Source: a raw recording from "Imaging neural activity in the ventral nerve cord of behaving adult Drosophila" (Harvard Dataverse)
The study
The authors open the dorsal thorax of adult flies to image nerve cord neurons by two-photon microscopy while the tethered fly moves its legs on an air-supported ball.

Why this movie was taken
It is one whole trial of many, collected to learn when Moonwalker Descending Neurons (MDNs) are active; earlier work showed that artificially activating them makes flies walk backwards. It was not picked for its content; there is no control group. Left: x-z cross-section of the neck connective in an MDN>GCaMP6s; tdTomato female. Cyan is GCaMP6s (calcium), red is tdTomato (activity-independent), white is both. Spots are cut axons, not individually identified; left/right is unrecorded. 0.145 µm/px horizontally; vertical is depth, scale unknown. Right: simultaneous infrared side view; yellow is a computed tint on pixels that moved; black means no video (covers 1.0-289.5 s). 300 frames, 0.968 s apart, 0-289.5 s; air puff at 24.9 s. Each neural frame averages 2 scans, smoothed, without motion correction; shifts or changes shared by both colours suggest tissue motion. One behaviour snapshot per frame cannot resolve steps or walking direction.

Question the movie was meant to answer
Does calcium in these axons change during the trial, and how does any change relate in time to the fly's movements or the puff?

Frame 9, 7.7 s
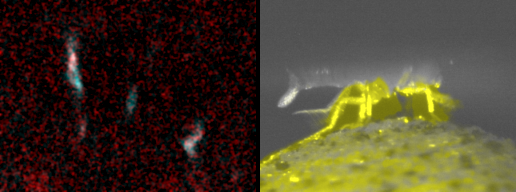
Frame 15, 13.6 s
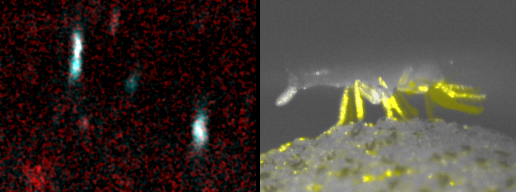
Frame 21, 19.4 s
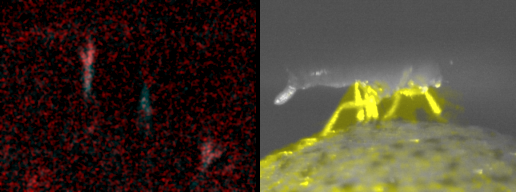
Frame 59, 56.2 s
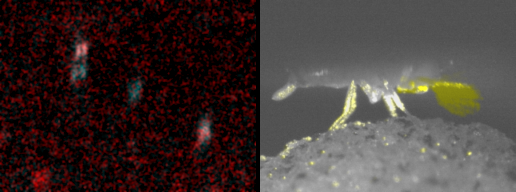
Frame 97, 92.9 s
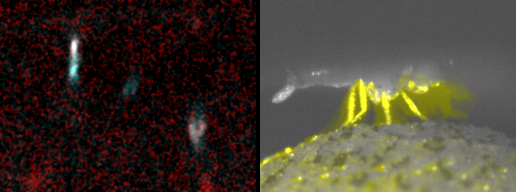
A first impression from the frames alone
Far rearward hind-leg reach appears in frames with raised or intermediate MDN calcium. Seen: among the frames shown, a leg stretches far out behind the body at 7.7, 164.6, 173.3, 231.4 and 280.8 s, and note 9 adds 162.7 s. In each the outer axons have a raised or intermediate ratio. I do not see such a reach in walking frames with tdTomato-rich axons, such as 19.4, 73.6, 123.9, 131.7, 140.4, 214.9 and 239.2 s. Note 9 dropped this posture because calcium at 173.3 s was lower, but it was still two to three times the quiet level. Established: in backward walking a leg swings rearward, and MDNs act strongly on hind-leg circuits. Inference: the reach could be a snapshot sign of backward stepping or of a backing or turning manoeuvre. The sample is small and chosen after looking.

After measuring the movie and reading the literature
Far-back hind-leg reaches loosely accompany moonwalker calcium
In one of two flies, moments when a hind leg stretches far out behind the body more often than not fell when "moonwalker" neurons were more active than usual (9 of 13 bouts), but there are clear exceptions, the second fly does not show it, and whether the fly was stepping backwards could not be tested.

Moonwalker descending neurons (MDNs) make flies walk backwards when activated. The first reader saw a hind leg stretched far behind the body only when calcium in these axons was raised or intermediate, and suggested backward stepping.

The decisive tests are missing or unfavourable. Walking direction during the reaches could not be measured: matching successive snapshots signs only slow ball movement, and there calcium was equal in both directions. The second fly does not show the pattern. Across all four movies, 35 bouts, there is no effect (p = 0.74).

The reaches themselves are real. Of the first reader's frames, however, only the bout at 162.6-164.6 s has clearly high calcium; the others are close to the walking median. "Raised or intermediate" covers about half of all walking frames. I scored 222 shuffled movement frames with calcium hidden, though I had already seen some. Eleven showed strict reaches, eight of them above the walking median, in eight bouts of which five were above it. The test is marginal by frame (p = 0.077) and negative by bout (p = 0.27). The claimed absence at low calcium is wrong: the leg reaches far back at 67.8 s and 279.8 s with ratios of 0.32 and 0.44. Brief rearward streaks in the air show no relation.

A second trial of the same fly agrees: seven of eight frames and four of five bouts above its median. Together, fly 3 has 9 of 13 bouts, with a bout-level p of 0.046, uncorrected for several tests. Fly 1 has 8 of 22, leaning the other way. Its reaches look more like ordinary swings, but I noticed that only after scoring.

Could the processing have made it? Two-scan averaging and tissue motion split the profiles, yet both sides agree and five ways of measuring give the same result; clipping would weaken the effect. One snapshot per second misses most leg movements, so the sample is thin.

What is seen is a weak co-occurrence in one animal. Its cause is untested. Chance (about 40%) and backward steps (about 35%) are close rivals, with searching or sweeping behind them. Backward steps would be expected: the source paper links MDN events to backward walking, and Feng et al. (PMC7710706, opened) report longer, higher hind-leg strides in MDN-triggered backward walking. Only the posture link with native activity would be new, and it is poorly supported. Tracking the original video against the recorded ball rotation in more flies would settle it.

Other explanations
(1) Chance and selection, about 40%. For: this movie per bout p = 0.27, 1606 per bout p = 0.08; streaks unrelated; all four movies pooled p = 0.74. Against: 1606 was not used to form the idea and agrees; bout-level p = 0.046 in fly 3.
(2) Searching, kicking or abdomen-directed sweeping in an aroused state, about 20%. For: frame 169 sweeps around the abdomen tip; 1606 frames 21 and 184 hold the leg in the air at abdomen level. Against: one snapshot cannot name the act.
(3) Measurement artefact, about 5%. Profiles are split by tissue motion and two scans are averaged, but left and right ratios agree (r = 0.92 and 0.91) and four mask sizes and a fixed box give the same result. Clipped GCaMP pixels are commoner in reach frames (6% vs 2%; 1606 14% vs 2%), which would shrink rather than create the effect.
(4) Moving versus resting: not the cause, since only movement frames were compared and ball movement hardly correlates with ratio (r = 0.09 and -0.01).

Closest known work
PMC7710706 (opened), Feng et al. 2020, is nearest: in MDN-triggered backward walking the hind legs take longer and higher strides and swing rearward; LUL130 lifts the leg and LBL40 gives the power stroke. Same: MDN drive tied to enlarged hind-leg movement. Differs: optogenetic activation with joint tracking, not native calcium. PMC6197219 (opened): native MDN calcium in these recordings tied to backward ball rotation; leg posture not measured in the passages read. PMC9605690 (search abstract only): populations of descending neurons in spontaneous behaviour. Left as new: only a weak co-occurrence of native MDN calcium with a hind-leg posture in one fly, 9 of 13 bouts.

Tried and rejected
Automated leg reach: found no correlation, but vertical ball movement is mistaken for a leg, so the null was not relied on. Ball direction from successive snapshots: only slow movements match (76 usable frames in the main movie, 69 in 1606), with no ratio difference by direction. Streak-only category: 12 frames in fly 3, shift -0.007, p = 0.94. Reaches plus streaks in fly 3: 31 frames, p = 0.044; without the first reader's frames p = 0.18. Excerpting: one snapshot stands for about 0.97 s of 30 fps video, so most reaches are missed and the absence of a reach in a frame means little.

